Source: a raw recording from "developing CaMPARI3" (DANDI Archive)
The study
CaMPARI is a fluorescent calcium sensor that violet light converts permanently from green to red while calcium is high. It also dims reversibly on binding calcium, opposite in sign to GCaMP. CaMPARI1 and candidate variants were expressed in mice with viral vectors and compared by two-photon imaging of visual cortex.

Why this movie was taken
It is one of many recordings made to compare variants. Here, variant 12 was delivered by retro-orbital PHP.N-capsid virus in living mouse phpV12-6; the depth is 90 µm by the recording's name. Excitation is 950 nm. Visual stimulation was given, but its type and timing are not stored; no violet-light timing is given. Left: fluorescence at fixed contrast (darker may mean more calcium). Right: same area, fall below each pixel's 85th percentile in noise units, 1 (black) to 15 (white). The clip runs 0-59.6 s, 150 frames 0.4 s apart, each averaging 12 raw frames. It is a 172x172 px crop enlarged 2-fold, smoothed; spatial scale unknown. Crop and excerpt were placed to include the clearest local dip in the authors' traces, so are not random. Motion and bleaching are uncorrected; these, stray light, vessel shadows and noise can also show on the right.

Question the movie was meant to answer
Does the sensor's fluorescence change during visual stimulation, where and when, and is any change local and reversible, as calcium activity would be, or field-wide?

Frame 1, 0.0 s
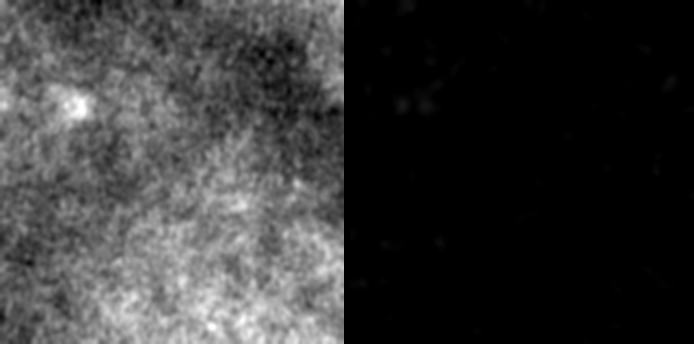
The tissue is the superficial visual cortex of a living mouse, whose cells carry CaMPARI variant 12 from a virus given through the blood. At about 90 µm, mouse cortex is usually layer 1 or its border with layer 2/3, where apical dendrite tufts and axons far outnumber cell bodies. That fits the diffuse, mottled fluorescence here, probably neuropil too fine to resolve. One compact bright spot may be a small soma or a thick process cut across, and the dim band on the opposite side may be a vessel's shadow or weakly expressing tissue.

When visual input makes neurons fire, calcium enters through voltage-gated channels and synaptic receptors, then is pumped out or sequestered. Calcium-bound CaMPARI dims and recovers on release, so activity should appear as a local, temporary loss of fluorescence. Permanent conversion would also need violet light, which is not recorded here.

At the start nearly all the tissue sits close to its own bright level: the dip map is almost black, with only faint flecks, two of them around the bright spot. This suggests most of the sensor is near its low-calcium state for this clip, though early frames may also look bright simply because bleaching has not yet accumulated. The flecks are too weak to call activity.

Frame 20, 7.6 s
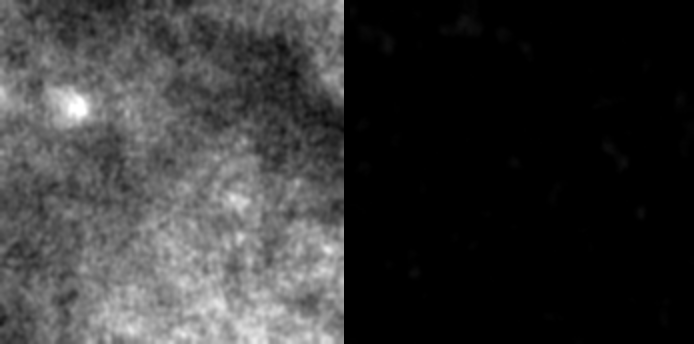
The cortical tissue shows no clear calcium response over these 7.6 s: the sensor stays near its bright, probably low-calcium level almost everywhere. The bright soma or process is not perfectly steady, though. Its core holds its brightness after about 1.6 s, but the flank away from the dim band starts faint, brightens until about 4 s, fades by 5.6 s and partly returns. The two flecks beside it at the start, gone by 1.2 s, belong to that first brightening. Sensor released from calcium after a burst before the clip could brighten so, but a slight shift of the brain could too. The faint flecks now scattered along one edge and through the neuropil have no precursor in the same places, so they don't mark active cells.

A few small bright points within the neuropil keep their positions, so they are probably real structures, such as dendrites or axonal swellings cut across, that hold more sensor. Their flicker is hardly larger than that of any neuropil spot of their size. Without stimulus times, this quiet could mean that no stimulus was on, that these processes did not respond, or that their calcium rises were too small for this variant to report.

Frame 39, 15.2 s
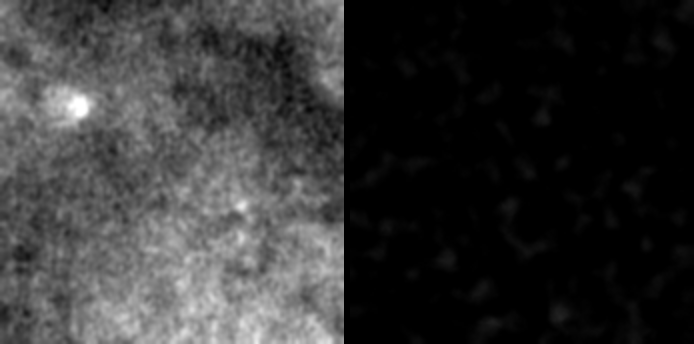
The cortical tissue still shows no clear calcium response. The compact bright soma or process keeps its core brightness throughout, so it gives no sign of a calcium rise large enough for variant 12 to report. The neuropil, however, has already begun a slow, field-wide fade, a few per cent of its signal by 15.2 s and somewhat larger where there is more sensor. A loss in proportion to sensor content fits bleaching or a slow drift in depth rather than firing, which should instead dim one dendrite or cell for several frames. The weak dips that become more numerous by 15.2 s, spread thinly with a pattern that changes from moment to moment, are probably this fade plus noise.

Within the neuropil, one small bright structure looks tighter at 14.0 and 15.2 s than at 7.6 s, without becoming brighter against its surround. Such flicker is close to what noise alone gives, so it says little about either calcium or focus. A dim patch beside it, seen repeatedly since 8.8 s, may be a poorly expressing cell or small vessel.

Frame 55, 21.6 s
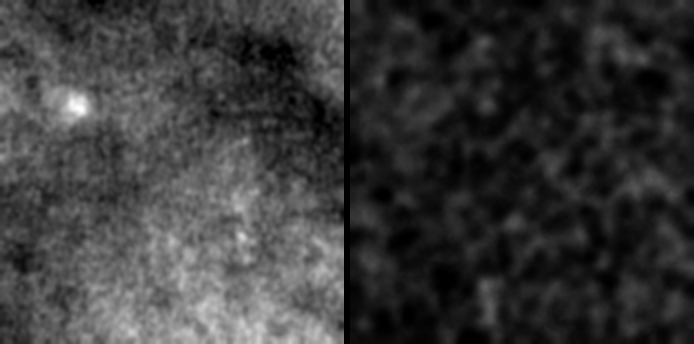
The compact soma or process begins to dim more than the tissue around it, within a loss that crosses the whole patch of cortex. From about 19-20 s to 21.6 s its flank loses roughly three times as much as the surrounding neuropil and its core also starts to fade, so it looks smaller. Calcium entering during firing could do this, since CaMPARI dims on binding, but the decline has only just begun and no recovery is visible yet.

The field-wide part is a different process. A fainter loss at 17.2 s had only partly reversed by 19.6 s, and the stronger one came within about 1.2 s, from 20.4 to 21.6 s, on top of the slow fade seen since early in the clip. The dim band loses as much as the brightest neuropil. Neuropil calcium, bleaching or blood absorbing more light should all remove signal in proportion to the sensor present, so an equal loss everywhere fits a change in stray or background light better. The tissue has not shifted sideways; a brief movement in depth is not excluded.

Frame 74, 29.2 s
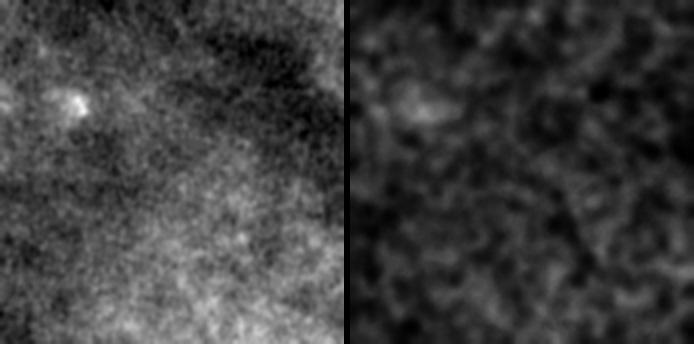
The compact soma or process now dims locally for the second time. Its first loss, begun at 21.6 s, deepened at 22.4-24.0 s, when the core lost about 10% of its estimated signal, roughly three times as much in absolute terms as the surround. The core had mostly recovered by 25.6 s, though the flank stayed faint. By 29.2 s a new loss covers the structure and the flank away from the dim band, leaving a smaller, crescent-like bright core. It developed within about 1.2 s, fast enough for calcium entry during firing.

Around it, the field-wide loss eases and returns repeatedly, weaker at 24.0 and 28.0 s and stronger at 26.8 and 29.2 s. These swings are nearly equal in dim and sensor-rich tissue, which fits changing background light better than bleaching, blood absorption or neuropil calcium. That cause cannot explain the extra loss over the soma. However, the local dips coincide with field-wide ones, so they may share a trigger, whether a visual stimulus or brain movement. The neuropil's fine pattern shows no clear matching blur, which weakens movement in depth without excluding it. Calcium remains possible, but unproven.

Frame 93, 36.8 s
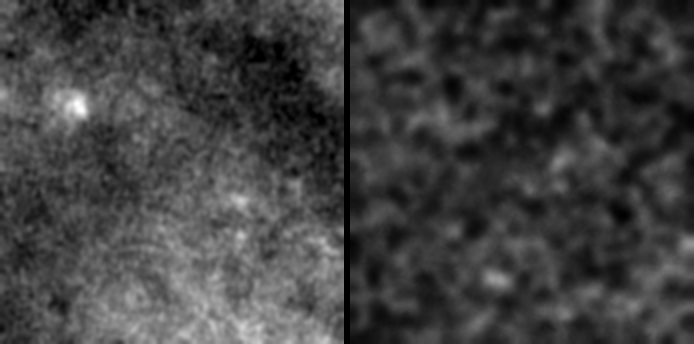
The compact soma or process has completed a local, reversible loss of sensor fluorescence, the deepest so far and the best candidate yet for a calcium response. Its dip reached a compact peak over the structure at about 30.0-30.4 s, when the core had lost roughly 13% of its estimated signal since 28.4 s and the surround about 6%. It stayed strong at 31.6 s, weakened by 32.8 s and was largely gone by 34.4 s, as the structure brightened again in the same place. A fall within about 1.6 s and recovery over roughly 4 s would fit calcium entering during a burst of firing, then being cleared. Purified CaMPARI1 releases calcium at about 0.29 per second (PMC6202339), a time constant near 3.4 s, so a variant of it could recover this slowly even if the calcium fell sooner.

The dip outlasted the field-wide swing I had tied it to: it was still visible at 32.8 s when the neuropil was quieter, whereas at 36.8 s the neuropil is weakly dim again and the structure shows no comparable loss. This weakens a shared change in light as the cause. A local depth shift remains possible. Two weak patches in the sensor-rich neuropil around 31-33 s were too brief to call activity.

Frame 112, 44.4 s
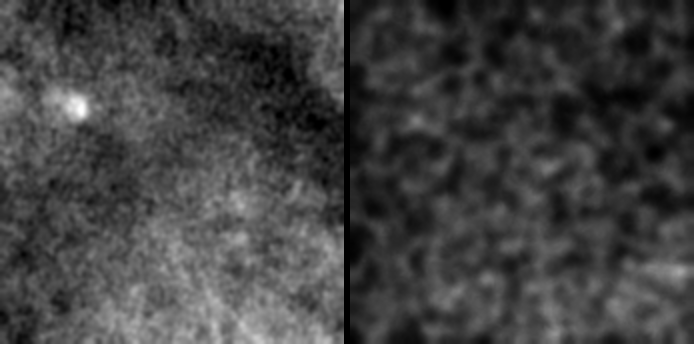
The compact soma or process loses sensor fluorescence again, almost as deeply as before and with less change around it. From about 36.4 s it dims to a trough near 39.6 s, when the core has lost roughly 10% of its estimated signal and the surround only about 2%. It rebounds in part by 41.2 s, stalls around 42 s, and has largely recovered by 44.4 s, brightening and broadening again. The fall took about 3 s, slower than the one at 30 s. Repeated or more spread-out firing, with calcium then cleared and released from the sensor, would fit this.

The small neuropil structures do not settle the cause. One, distinct at 36.8 s, fades as the soma dims but is still faint when the soma has recovered; another nearby becomes clearer near 39.6-40 s. These changes are about as large as noise gives in any spot of that size, and the neuropil's overall fine pattern shows no clear loss of sharpness. A small shift in depth is therefore possible but not demonstrated, and a field-wide cause is harder to argue here. Elsewhere the neuropil stays weakly and patchily dim, with no other persistent local response.

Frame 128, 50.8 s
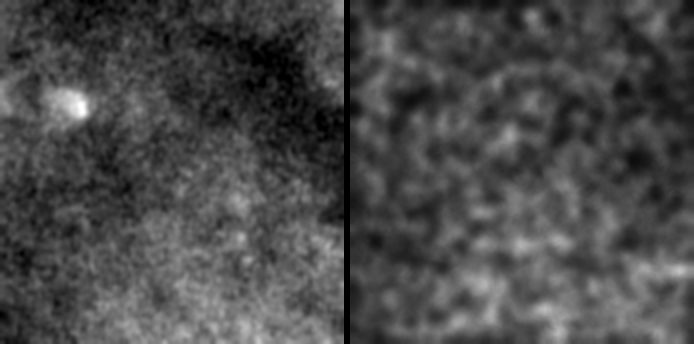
The compact soma or process shows another local dip, weaker than those at 30 and 39.6 s. Between about 47 and 48.4 s its core and flank both fade relative to the tissue around them, and by 50.4 s both have brightened again, the flank to its strongest of the clip so far. A modest burst of calcium entry followed by release could do this. A small movement in depth could too, especially as the flank overshoots.

The neuropil continues the slow fade that has run since early in the clip. It looks strongest in the brightest neuropil, farthest from the dim band, because the accumulated loss scales with the sensor present: sensor-rich tissue and dim band have each lost about a fifth of their estimated signal. That fits bleaching or slow drift, with smaller fluctuations on top, such as the easing at 49.6 s. An arc of stronger loss in this neuropil at 48.8 s is too brief and irregular to assign to one process.

The soma's core, between dips, has lost much less than the neuropil. Uniform bleaching or absorption should dim both alike, so slow drift favouring this structure, or a different sensor turnover in it, probably contributes.

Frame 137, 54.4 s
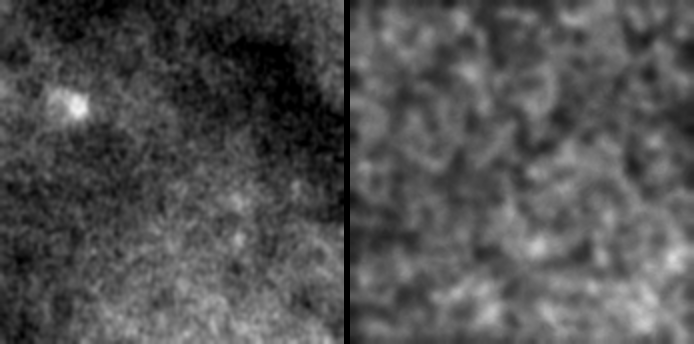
The neuropil stays below its bright level, and by 54.4 s a further loss has spread more evenly, reaching tissue around the soma or process. The long-running part fits bleaching or slow drift in depth better than a burst of neuronal calcium; the newer, even part resembles the earlier field-wide swings. Sustained shared activity isn't excluded.

One small neuropil structure, perhaps a dendrite or axonal swelling, fades from about 52 s, and a small dip holds at its position from 53.2 to 54.4 s. Calcium entry could dim it this way, but spots of that size fluctuate nearly as much throughout the neuropil, and its neighbours show no consistent opposite change, so noise is at least as likely. A faint ring of loss in the brightest neuropil lasts from 52.0 to 53.6 s, then breaks up. It might trace a process, but noise could also produce it.

The soma or process keeps its brightness over its surround. Its flank fades and its core tightens to a rounder shape by about 53.6-54 s without a matching strong dip. Its apparent size can therefore change without the large fluorescence loss seen at 30.4 s, so shape alone is weak evidence for calcium.

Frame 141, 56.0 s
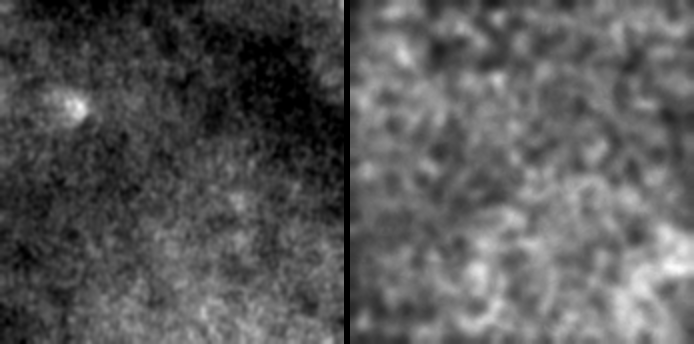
The soma or process dims locally once more while the whole field loses fluorescence. Between 54.4 and 56.0 s its core falls by about three times as much as the tissue around it and the structure looks fainter and narrower. The loss does not stand out as a compact dip because the surroundings are falling too, but measured against them it approaches the size of the dip at 39.6 s. Renewed calcium entry is possible. The coincidence with a field-wide fall again leaves a shared cause, such as movement in depth, open.

The neuropil's own loss is broad, nearly as large in the dim band as in sensor-rich tissue, so changing background light probably contributes on top of the slow fade. It looks strongest in one stretch of sensor-rich tissue at the far side from the soma, where a weak patch at 54.4 s grows into an irregular band by 56.0 s. A bundle of active dendrites or axons could dim this way, but smoothing can also make noise seem to persist from frame to frame.

The small neuropil dip noted at 53.2-54.4 s breaks up by about 55.2 s, so it gains no support as calcium.

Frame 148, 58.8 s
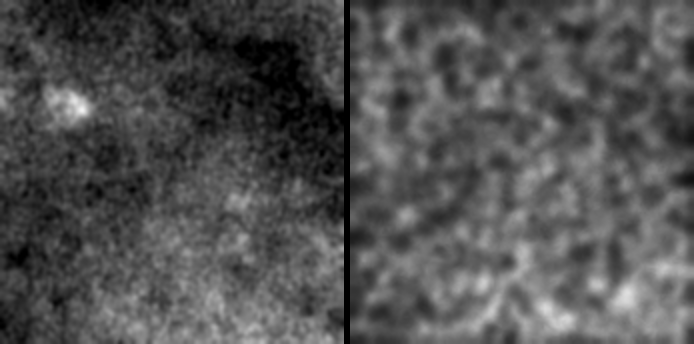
The field and the soma or process both begin to recover. The soma's local loss bottoms at about 57 s, when its core has lost roughly 12% of its estimated signal since 54 s and the surround about 6%. By 58.4 s its flank has returned and its core has regained part of the loss. This is another reversible dip, close in size to that at 39.6 s, though recovery is incomplete. The neuropil is lowest at about 56.8 s and regains part of its signal by 58.8 s, so bleaching can't explain the whole of the late decline.

The irregular band of loss far from the soma contracts to one compact patch near the edge of the cropped tissue. The patch holds its place and stays strong from 56.4 to about 58.0 s, then is mostly gone by 58.4-58.8 s. Calcium cleared from a few active dendrites or axons could produce this, making it a weaker local candidate, but its size is near the limit of what noise gives elsewhere. A small ring of loss at 57.6-58.0 s dissolves and is probably noise.

Because soma, patch and field recover together, movement in depth or another shared cause remains possible. The dip at 30.4 s is still the clearest calcium candidate.

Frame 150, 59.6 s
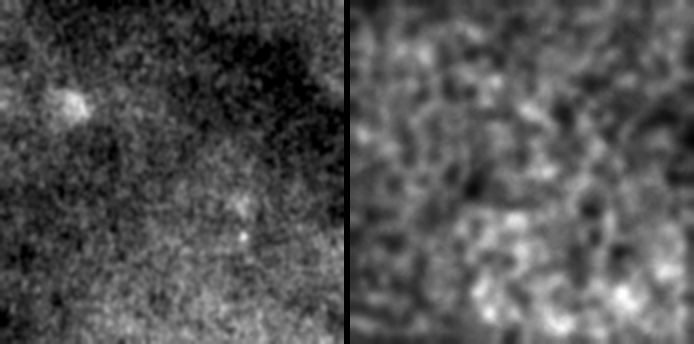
The neuropil holds the partial recovery reached at 58.8 s: its overall level barely changes to 59.6 s, and the sensor-rich part does not fall again. Several patches there, two already visible at 58.8 s, look deeper, but tissue between them looks correspondingly less dim, and the last frame is noisier because smoothing in time has no later frames to draw on. They are therefore weak evidence for active dendrites or axons, and the clip ends before any could reverse.

One fine neuropil point, probably a dendrite or axonal swelling, sharpens over the same 0.8 s. Brightening is opposite to this sensor's calcium response; a small shift in depth or the extra noise could cause it. The soma or process narrows slightly as its flank fades, within its usual fluctuation, and no compact dip returns over it.

Overall, the neuropil showed a slow fade with field-wide swings on top, probably bleaching or drift plus changing background light. The soma dimmed locally and reversibly several times, most deeply at about 30 s. It remains the best calcium candidate, but calcium and any link to visual stimulation stay unproven.

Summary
CaMPARI variant 12 dims when calcium binds and recovers on release, so firing should appear as a local, temporary loss of fluorescence. In this superficial visual cortex, most signal comes from unresolved neuropil, probably dendrites and axons, plus one compact soma or thick process. A slow fade ran from the first seconds to the end and removed about a fifth of the neuropil's estimated signal, in proportion to the sensor present. From about 17 s, field-wide losses came and went on top of it, including one beginning at 20.4 s. The soma or process also dimmed locally, relative to its surround, at 22-24 s, most deeply at about 30 s, and again near 39.6, 48 and 57 s. The 30 s dip fell within about 1.6 s and largely recovered by 34.4 s. The field was lowest at about 56.8 s and partly recovered by 58.8 s, holding there until the clip ended.

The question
The movie answers this partly. Fluorescence changes, and both kinds occur. The soma's losses are local and reversible, as calcium entry and clearance would be: at 30 s its core lost roughly 13% against 6% around it, and at 39.6 s roughly 10% against 2%. The tissue did not shift sideways and the neuropil's fine pattern did not clearly blur with these dips, but movement in depth is not excluded. The swings at 21.6 s and 56.8 s are field-wide and nearly equal in dim and sensor-rich tissue, which fits stray or background light better than neuropil calcium, blood absorption or bleaching; the slow fade fits bleaching or drift. Without stimulus times, no change can be tied to vision. Because this excerpt was chosen for its clearest dip, it cannot show how common such events are.

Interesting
First, the soma or process dimmed about five times from 22 s on, some 7-9 s apart. This could be firing at a repeated stimulus: related visual-cortex recordings with these sensors showed gratings for 4 s with 4 or 8 s of grey (PMC9871923). I am fairly sure of the dips, but confidence in the stimulus link is low, with few cycles and the timing not stored. Aligning many repeats to the stimulus, with a calcium-insensitive marker alongside, would test it.

Second, the field-wide swings took about as much from the dim band as from the brightest neuropil, whereas in two other recordings of this variant fast swings were larger where the tissue was brighter. Leaking screen light or detector background could do this. Confidence is moderate. Recording with the laser blocked while the stimulus runs would separate light from tissue.

Third, over the minute the neuropil lost about a fifth of its estimated signal but the soma's core, between dips, only about half that share. Slow drift in depth favouring the soma, or unequal bleaching, could explain it. Confidence is moderate, because the zero level had to be estimated. Imaging at several depths, with a structural marker, would decide.

